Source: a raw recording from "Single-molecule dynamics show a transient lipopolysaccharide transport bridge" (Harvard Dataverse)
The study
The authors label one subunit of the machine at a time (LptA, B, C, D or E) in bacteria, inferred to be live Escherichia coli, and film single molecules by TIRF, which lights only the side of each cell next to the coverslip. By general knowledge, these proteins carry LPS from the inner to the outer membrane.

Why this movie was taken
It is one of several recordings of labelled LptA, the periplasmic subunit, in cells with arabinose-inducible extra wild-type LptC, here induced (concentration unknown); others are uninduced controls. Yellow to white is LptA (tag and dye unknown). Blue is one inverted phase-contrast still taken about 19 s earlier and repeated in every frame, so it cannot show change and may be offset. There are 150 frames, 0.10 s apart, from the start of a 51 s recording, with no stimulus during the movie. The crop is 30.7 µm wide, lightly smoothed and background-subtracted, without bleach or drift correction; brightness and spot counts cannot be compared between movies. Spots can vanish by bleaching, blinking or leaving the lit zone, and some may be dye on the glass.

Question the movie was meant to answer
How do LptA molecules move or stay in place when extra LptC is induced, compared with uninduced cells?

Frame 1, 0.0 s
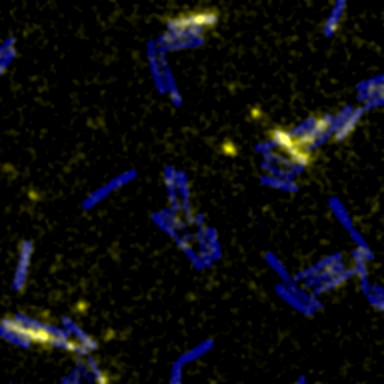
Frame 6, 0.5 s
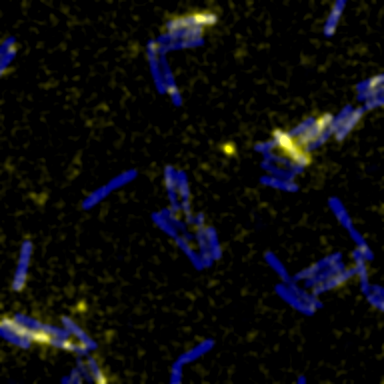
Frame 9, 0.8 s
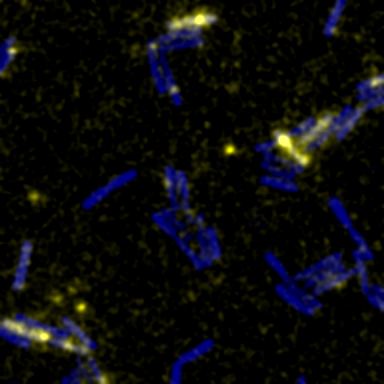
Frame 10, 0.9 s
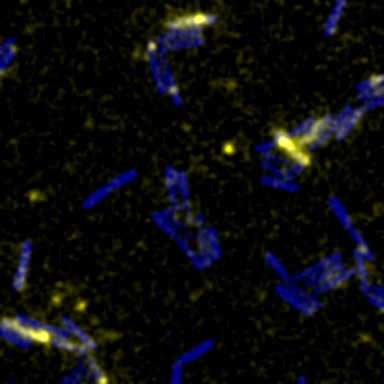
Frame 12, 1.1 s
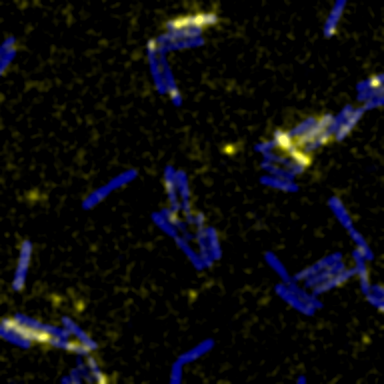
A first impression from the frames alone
Extra LptC goes with LptA that stays compact but drifts instead of staying fixed. Frames: here several compact LptA spots creep about 1 µm along their cells (bent group, central group, neighbour of the crossing cell) while off-cell spots stay put. Earlier tracking recorded in the summary found about 7 to 18% of isolated spots fixed in four induced recordings, against about 74 and 86% in two uninduced ones. Established: LptA joins LptC in the inner membrane to LptD/E in the outer membrane, and outer-membrane proteins are strongly confined. Inference: surplus LptC may titrate LptA out of complete bridges onto mobile inner-membrane sites, so bridge number would depend on subunit balance. Only two controls with few spots, crowding and dye under cells keep this moderate.

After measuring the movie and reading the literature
Extra LptC goes with wandering LptA molecules
In all four recordings with extra LptC most trackable spots of its partner LptA wander slowly along the cell, whereas in both recordings without it most stay put; the cause is untested, and about as many fixed spots per cell area remain.

What the mechanism needs was not available: no arabinose-only control, no non-binding LptC, no matched dye dose among the movies offered. What follows is a solid association with an untested cause.

LptA is the periplasmic link of the machine that carries LPS from inner to outer membrane. A complete bridge should be held still by its outer-membrane anchor, while LptA bound only to inner-membrane LptC should wander (established knowledge and inference). The first reader claimed that extra LptC shifts visible LptA from fixed to wandering.

The observation holds in six of six movies. With one tracker, 81 of 638 well-separated on-cell tracks are fixed in four induced recordings, against 44 of 65 in two uninduced ones. Synthetic fixed spots added to every movie were called fixed 97-100% of the time and synthetic slow movers never, so the tracker does not create the gap. It persists for spots more than 2 um apart and for equal track lengths. Drift is at most 2 nm/s. The motion is a slow random walk near 0.025 um2/s, not demonstrated directed drift.

Against it: fractions depend on linking, with one induced movie reaching 48%; one control drops to 40% fixed among ten late-starting tracks; off-cell spots are cleanly fixed only in the main movie; and at movie level four against two cannot reach p below 1/15.

The interpretation is only partly supported. A slow membrane-tethered pool fits the speed and known LptC-LptA binding. That LptA is pulled out of bridges, lowering their number, is not shown: fixed spots per cell area are similar (34-77 against 50-64 per 1000 um2), while mobile spots are at least tenfold denser on induction. Unbridged LptA may simply be too fast to see until LptC slows it. These densities are uncalibrated, come from spot-rich crops, and induced files carry a '05dye' tag that the controls lack, so this is a caution rather than a counter-result.

This is the comparison the experiment was built to make. The record deposits these movies as Figure 2 panels e-g of 'Single-molecule dynamics show a transient lipopolysaccharide transport bridge'. The paper could not be opened, so that it reports this direction is inferred, at about 90%. The nearest result opened is that LptC overexpression abolishes LptF(R212G)-LptA crosslinking (PMC9972910), with no tracking. The finding is real here but almost certainly the source paper's own, hence a low score. The similar density of fixed spots is what remains to test, with matched labelling.

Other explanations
1. Visibility (about 40% as a contributor, compatible with the best explanation; untested). In uninduced cells unbridged LptA may move too fast to form a spot in 100 ms; LptC slows it into view, so the fixed fraction falls without bridges being lost. FOR: fixed density similar, mobile density at least 10-fold higher; slow mobile spots would have been seen in controls, since synthetic ones were recovered. AGAINST: densities uncalibrated; haze uninformative after background subtraction.
2. Labelling or day difference (about 15%; cannot be excluded). Induced files carry '05dye', controls do not, and one control has a different date tag. AGAINST: both controls agree and the gap holds for sparse spots.
3. Arabinose or general overexpression rather than LptC (about 10%; not testable here).
4. Dye on glass under control cells (<10%). AGAINST: 27 and 46 fixed per 1000 um2 on cells versus 2.2 and 3.4 off cells, but each off-cell value rests on one track and dye could stick to cells themselves. In main, 22.5 on (n=3) versus 14.9 off (n=10): many of its few fixed spots may be glass.
5. Mislinking or crowding (<5% as whole cause). Link radius shifts fractions, but 97-100% of synthetic fixed spots in induced movies stayed fixed, outside very bright areas.
6. Drift or moving cells (<2%): at most 2 nm/s.

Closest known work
Nearest result opened: PMC9972910 (passages): LptC overexpression abolishes LptF(R212G)-LptA crosslinking. Same: extra LptC redirects what LptA contacts. Differs: suppressor mutant, crosslinking, no tracking. Left over relative to it: single-molecule mobility of LptA in otherwise bridge-competent cells, which is very probably the source paper's own result.
- PMC10842706 (source; tried, could not be opened): same movies and comparison by its deposit record; stated result unread.
- PMC7237710 (opened at passages): two-hybrid LptC-LptA binding, tagged LptA titrated by native LptA. No dynamics or LptC excess.
- PMC4986956 (opened at passages): LptC(G153R) detrimental to growth; no imaging.
- PMC3944529 (opened at passages): review of Lpt bridges; nothing found on LptC excess or mobility.
- PMC8727689 (abstract only): LptA connects the sub-complexes; Lpt complex stability depends on LPS.
- PMC13742822, PMC12738788, PMC13661569, PMC10794137 (opened by word search): nothing relevant returned.

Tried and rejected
- First noise-based threshold: far too permissive because the background is clipped at zero; replaced using off-cell versus on-cell counts.
- Crowding, track length, brightness halves, bright areas, threshold and link radius: all keep the order, though fractions and margins change.
- Synthetic fixed and mobile spots: the tracker is not biased between movies.
- Processing or excerpting: no averaging or projection was used for tracking. Smoothing and static background subtraction are common to all movies and did not make synthetic fixed spots move. No duplicated frames. Taking the first 15 s does not create the gap (early and late starts both show it, weaker in other5). Spot-rich cropping could bias densities and cell choice, and cannot be excluded.
- Drift, and glass dye as main source of control fixed spots: rejected.
- Haze as a readout of fast LptA: uninformative.
- Eight literature searches: no open paper found tracking LptA under LptC excess.

